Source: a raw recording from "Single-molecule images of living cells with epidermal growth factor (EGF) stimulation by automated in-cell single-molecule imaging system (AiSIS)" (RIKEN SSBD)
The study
An automated microscope filmed one short movie per well from the inner 60 wells of a 96-well plate, in sequence on one day (inferred from file names); 33 wells are available. In the group's paper on this system, serum-starved CHO-K1 (Chinese hamster ovary) cells expressing human EGF receptor tagged with GFP were found, focused and imaged automatically, and a robot added EGF (up to 60 nM) or mock solution.

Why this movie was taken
It is one well of that series, not chosen for what it shows. Its EGF dose or mock status and the time since addition are unknown; 'AD' in the file name may mean after addition. No addition is recorded during the movie. Grey is EGFR-GFP in the basal membrane, by TIRF at 488 nm (label and optics inferred). A spot can be one receptor, a cluster or unresolved neighbours. Single field, 37 µm across, 0.072 µm per pixel; 100 consecutive frames, 33 ms apart, 0 to 3.3 s. Scaled to 8 bits (brightest spots may be clipped; brightness not comparable between movies), lightly smoothed, fixed contrast, no time binning or photobleaching correction.

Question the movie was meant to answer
How are EGFR-GFP spots distributed on the basal membrane, and how do their positions, number and brightness behave over 3.3 s?

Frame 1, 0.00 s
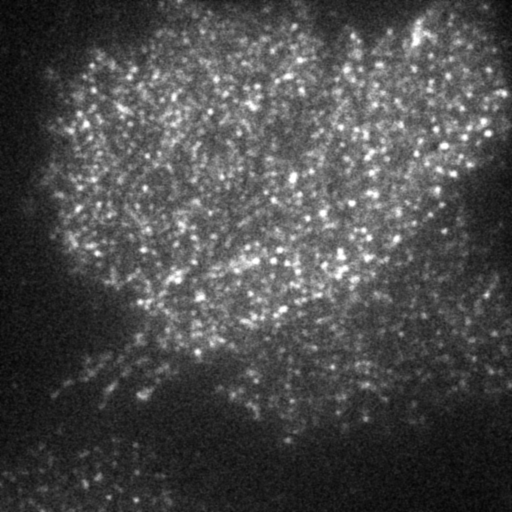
EGFR is a receptor tyrosine kinase that diffuses in the plasma membrane as monomers and some preformed dimers. From other work, EGF binding stabilises dimers, the kinases phosphorylate each other's tails, adaptors such as Grb2 dock there, and receptors slow, cluster and enter clathrin-coated pits. The movie probes the mobility side of this: over 3.3 s, freely diffusing receptors should wander or blur between frames, while confined, clustered or pit-trapped ones should hold their place.

At the start, EGFR-GFP already covers the basal membrane of one strongly expressing cell, or possibly two closely apposed ones, as hundreds of spots over a diffuse haze. The haze is probably receptors too crowded or fast to resolve, plus out-of-focus and cell background. Spots differ widely in brightness, and the brightest, probably several receptors each, are commoner toward the right and lower margins than in the centre. Dimmer neighbours below probably express less receptor or adhere less closely. Thin processes reaching from the lower left margin also carry receptor, and look like retraction fibres or filopodia.

Such bright spots would suit EGF-induced clusters, but also basal clusters, coated pits or endosomes near the membrane, so one frame cannot tell whether this cell has been stimulated.

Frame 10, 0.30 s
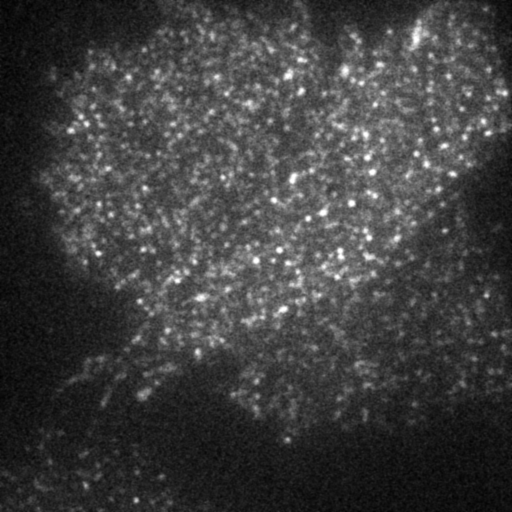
The receptors now separate by mobility, and more of them hold still than free diffusion would allow. Nearly all of the brightest EGFR-GFP spots in the right-hand part of the cell, and most in the left, keep their places to within roughly 0.1–0.2 µm over 0.3 s. A receptor diffusing at about 0.2 µm²/s, within the roughly 0.1–0.4 µm²/s reported for EGFR-GFP in CHO cells [PMC6650801], would wander about 0.5 µm in that time, so these spots are probably confined: clusters held by the cortical skeleton, coated pits, or endosomes docked near the membrane. The hold extends to spots of middling brightness: more than half of all resolvable spots match a spot at the same site, against about one in ten by chance. Only the faintest quarter mostly fail to match, as mobile monomers would, although noise, overlap and bleaching also remove faint spots.

Receptor signal already falls across the cell, by about a fifth on the left and an eighth on the right, in the haze and in many spots that stay put. GFP photobleaching or light-driven switching to a dark state explains this best, since endocytosis of so many receptors would take minutes. Neither the confinement nor the fading shows whether EGF is bound, because unstimulated cells also have confined and immobile receptors [PMC4648588].

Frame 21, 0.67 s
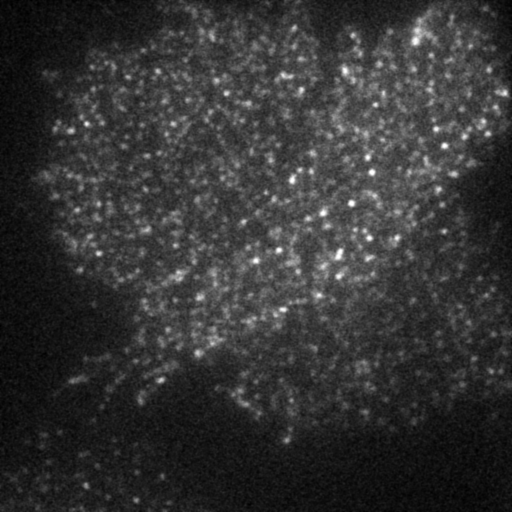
Confinement outlasts the first third of a second for a core set of EGFR-GFP spots. Of the twenty brightest in the central and right-hand parts of the cell, eighteen remain within about 0.1 µm of where they were at 0.30 s, and a few near the left margin also stay, whereas free diffusion at the rate assumed earlier would carry them about 0.5 µm. That favours receptors anchored in coated pits, cortex-held clusters or docked endosomes over slow wanderers.

Other bright spots are less durable. About one in six of them loses more than half its signal at its site within roughly 0.1–0.15 s, without visible drift. One near the cell centre loses only part, dimming from about 0.53 s and persisting at its site at 0.67 s. Such quick losses suit bleaching of one or a few GFPs or release of receptors, rather than slow internalisation, but the frames cannot separate these.

The haze and dim spots keep fading, consistent with continued bleaching. Along the thin processes, receptor signal redistributes, brightening in some stretches, probably by diffusion along the tubes or small movements of them within the TIRF field.

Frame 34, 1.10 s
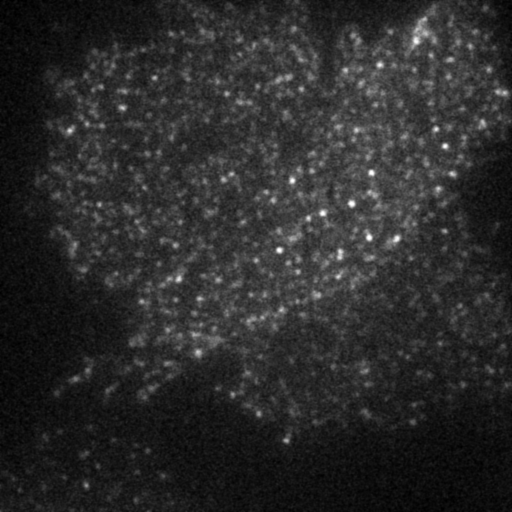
The anchored EGFR-GFP population is thinning by losing signal in place rather than by moving. About eight of the brightest spots in the central and right-hand parts of the cell still sit within roughly 0.1 µm of their 0.67 s positions, whereas free diffusion at the rate assumed earlier would carry them about 0.6 µm. Anchored assemblies, such as clusters or coated pits, remain the likeliest explanation.

Some neighbours give out without drifting. One bright spot fades almost into the background by about 0.87 s. Another drops sharply by 0.73 s, then persists dimly at the same site, and an elongated spot dims into two separate points about 0.5 µm apart. Such partial losses fit bleaching in spots holding several GFPs, though some receptors may have escaped. The haze also keeps fading, most clearly in the left part of the cell.

Along the thin processes, and in a streak at the upper right margin that lengthens, receptor signal redistributes, probably through diffusion or membrane movement. None of this establishes EGF stimulation.

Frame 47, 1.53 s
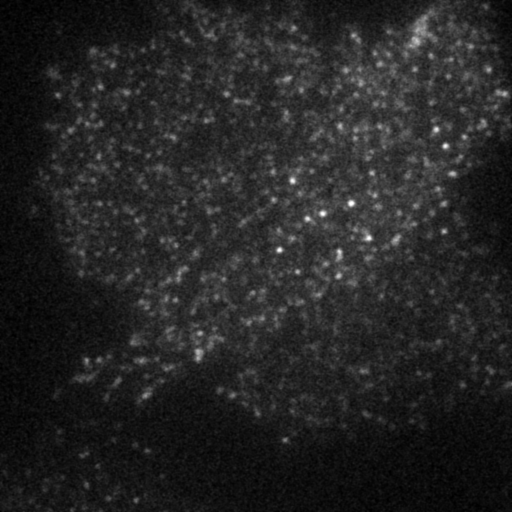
The anchored EGFR-GFP assemblies keep their sites while their signal wears down unevenly. Most of the brightest spots in the central and right-hand parts of the cell remain within roughly 0.1 µm of their 1.10 s positions, so some have now held for over a second, long enough for free diffusion at the assumed rate to carry them about 1 µm.

One right-central spot dims in place over several frames to near background, rather than vanishing in one step. That fits a cluster losing several GFPs to bleaching, though gradual receptor escape or a slight retreat from the TIRF field could look similar. Bright spots near the left margin also dim, as does the haze.

Left of the central spots, receptor signal along a streak about 3 µm long stands out best from about 1.33 s. It is not newly assembled: receptors were already weakly aligned on the same line in the first second, and the streak shows more clearly as the haze thins. Its persistence makes chance alignment unlikely, and receptor along a membrane fold or the border of two apposed cells probable. Nothing here identifies EGF stimulation.

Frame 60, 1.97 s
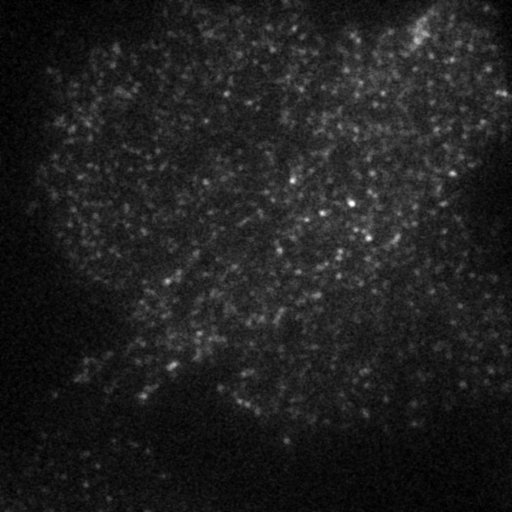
The anchored EGFR-GFP assemblies still hold their sites but keep losing signal, and not all in the same way. The brightest, right of centre, shows no clear loss: its core is too bright for the display scale to report, but its unclipped flanks stay steady. Several neighbours dim within about 0.1 µm of their 1.53 s positions. One near the right margin stays bright until 1.67 s, then falls over about 0.15 s, reaching near background by 1.83 s. So quick a loss in place suits bleaching of one or a few GFPs, although receptor release remains possible. Another, below the central group, dims, recovers by 1.73 s and dims again. Such reversals suggest GFP blinking, passing receptors or noise, so a single dip cannot be read as loss of a receptor.

The streak left of centre fluctuates and looks shorter, but it reappears along the same line, which again favours a membrane fold or cell border. Along the thin processes most receptor signal weakens while one short stretch brightens, probably as receptors or membrane shift locally. EGF status remains undetermined.

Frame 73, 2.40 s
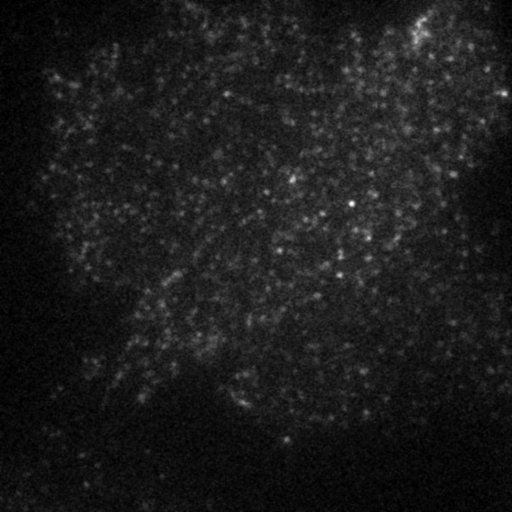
The anchored EGFR-GFP assemblies keep their sites, and one now shows a stepwise loss. The spot just left of the brightest one drops between 2.03 and 2.10 s, then stays dim at the same site through 2.40 s. That fits a cluster in which some GFPs bleached, though some receptors may have left. The brightest assembly has not moved, whereas free diffusion at the assumed rate would carry it about 0.6 µm, but it is beginning to lose signal: its flanks weaken by roughly a quarter from about 2.17 s, a loss hidden in its core because that still reaches the top of the display scale. Two lower spots brighten and dim in place, so a brief gain is no firmer evidence of receptor recruitment than a brief dip is of loss.

Left of centre, the receptor streak forms part of a line 8–10 µm long, reaching toward the thin processes. Weaker signal followed this course earlier, so the line is becoming easier to see rather than growing. This strengthens the case for a cell border or membrane fold. One process gains signal while bright stretches on its neighbours fade, probably through receptor diffusion or membrane movement, plus bleaching. EGF status remains undetermined.

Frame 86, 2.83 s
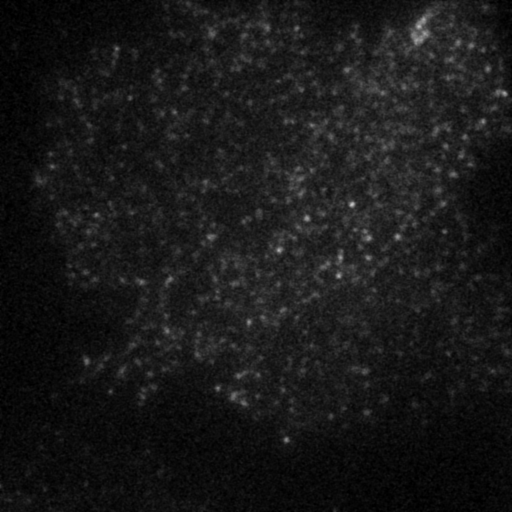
The most persistent EGFR-GFP assembly keeps weakening without leaving its site. Still bright at 2.60 s, it loses roughly a quarter to a third of its core signal between 2.63 and 2.70 s and only partly recovers by 2.83 s, staying within about 0.1 µm. That fits a multi-receptor cluster that has lost some GFPs, though the partial recovery means blinking or noise contributes. Up and left of it, another bright spot loses its compact core between 2.47 and 2.60 s, leaving a dim, diffuse patch. Bleaching over a receptor-rich membrane patch would look like this, as would a cluster loosening or a slight retreat from the membrane.

Two other anchored spots flare briefly in place, at 2.60 and 2.77 s, too short-lived to show lasting recruitment.

The streak left of centre weakens slightly by 2.83 s. Receptor haze is flat on its left and rises by about a quarter over the 2 µm to its right, a gradual shoulder rather than a sharp step. This is compatible with a border between apposed cells, where one edge may overlap the other, but does not exclude a fold. EGF status remains undetermined.

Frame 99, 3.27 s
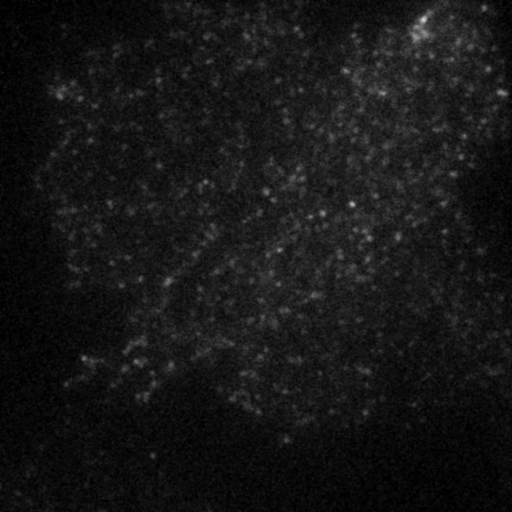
The last interval shows two kinds of order in the receptor population: anchored points and lines. The brightest EGFR-GFP assembly stays within about 0.1 µm of its 2.83 s site, where free diffusion at the assumed rate would carry it about 0.6 µm. Neighbours below it dim in place, consistent with continued bleaching, but the spot just left of it regains signal at its own site, nearly doubling by 3.20 s and staying up to 3.27 s. GFP blinking or receptors entering the same trap could do this.

Receptor signal also falls along three roughly parallel lines, each about 4 µm or longer, running toward the thin processes. All three fluctuate without a lasting change. Only the leftmost borders the rise in haze, so it may still be a cell border; the others fit membrane folds or receptors along actin bundles better.

At the upper left margin, a patch brightens again by 3.20 s. It flickered similarly before, so passing receptors or small membrane movements are likelier than lasting recruitment.

Over 3.3 s, then, many of the brighter spots, most on the right-hand side, stay confined: of the fifty brightest at 0.67 s, about 29 still have signal at their site, against one or two expected by chance. The faintest spots cannot be followed, and signal declines mainly through probable bleaching. EGF status remains undetermined.

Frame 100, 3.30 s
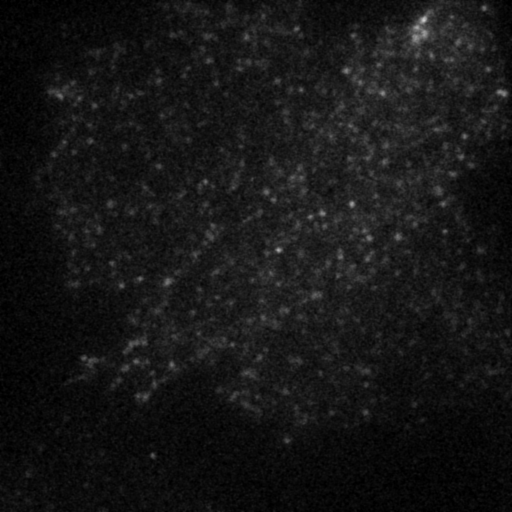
The receptor pattern is essentially unchanged over this single 33 ms step. The anchored EGFR-GFP assemblies in the central and right-hand parts of the cell stay within about 0.1 µm, but that is weak evidence of confinement here, since even free diffusion at the assumed rate would carry a receptor only about 0.16 µm, and successive frames partly share the same signal. The case for anchoring rests on the earlier, longer intervals.

About two-thirds of resolvable spots still match between these two frames. The failures fall mostly among the faintest quarter, of which only about a third match. Over so short a step, diffusion at that rate cannot account for most of these losses. Low photon counts, GFP blinking and overlapping neighbours probably contribute much, with faster receptors possible. Small brightness changes in anchored spots, and along the thin processes, are within frame-to-frame flicker.

The movie thus ends with persistent confined receptor assemblies, spots of middling brightness that also largely hold their places, and a faint population whose mobility remains unmeasured. Without a known control or dose, none of these shows whether EGF was bound.

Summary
EGFR is a receptor tyrosine kinase. From other work, EGF stabilises its dimers and promotes tail phosphorylation, clustering, slowing and entry into coated pits. Here EGFR-GFP begins (0.00 s) as hundreds of spots over haze in the basal membrane of one or two strongly expressing cells, with dimmer neighbours. Over 0.3 s more than half of the resolvable spots hold their sites within about 0.1–0.2 µm, nearly all of the brightest among them. These are probably cortex-held clusters, coated pits or docked endosomes. Only the faintest spots mostly cannot be followed. By 1.97 s many anchored spots have faded in place, some within about 0.15 s, while a few stay bright. The most persistent weakens from about 2.17 s, with a sharper drop by 2.70 s, yet is still at its site at 3.30 s. By then total signal is down to about a fifth on the left and a third on the right. Bleaching, or light-driven switching of GFP to a dark state, probably dominates, since internalising so many receptors would take minutes. Receptor signal along the processes redistributes repeatedly. Lines of receptor, weakly traceable from the start, stand out from about 1.33 s as the haze thins. The movie never shows whether EGF was bound.

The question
Partly answered. Receptors are spread across the basal membrane, but durable bright spots concentrate in the central and right-hand regions (0.00, 0.67 and 1.97 s). Positions are clear for the bright and middling spots: of the fifty brightest at 0.67 s, about 29 still have signal within 0.15 µm of their site near 3.2 s, where chance would give one or two and free diffusion at about 0.2 µm²/s would give almost none. Spots clear of the noise fall from roughly 890 to 500, and dim, but bleaching lowers detectability, so this does not show fewer receptors. Brightness of the strongest spots is clipped for the first one to two seconds, so their early fading is hidden. Mobility of the faintest spots and the haze, receptors per spot and EGF effects are unanswered. Tracking with sparser labelling and dose-matched controls would be needed.

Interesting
1. Signal returns at a fixed site. The spot just left of the brightest drops at 2.03–2.10 s, is faintest near 2.83 s, then nearly doubles by 3.20 s and stays up to 3.30 s. A trap might recapture receptors, or GFP may blink. The recovery is fairly clear, its cause uncertain. Two-colour imaging with clathrin and a photostable EGFR tag would help.

2. The thin processes and an upper right marginal structure keep roughly half of their signal while the cell body keeps a fifth to a third. Unbleached receptors may arrive from membrane beyond the TIRF field, or membrane may shift or fold there. The contrast is moderately sure, the exchange a guess. Local bleaching and recovery, alongside a membrane dye, would separate these.

3. Haze fades further on the left, with a receptor line along part of the gradual rise toward the right. This suggests two cells differing in receptor supply or adhesion, though uneven illumination could contribute, since the separate neighbour at the lower left corner also fades fast. A border is plausible but not established. A membrane dye, interference reflection imaging and an illumination map would test it.

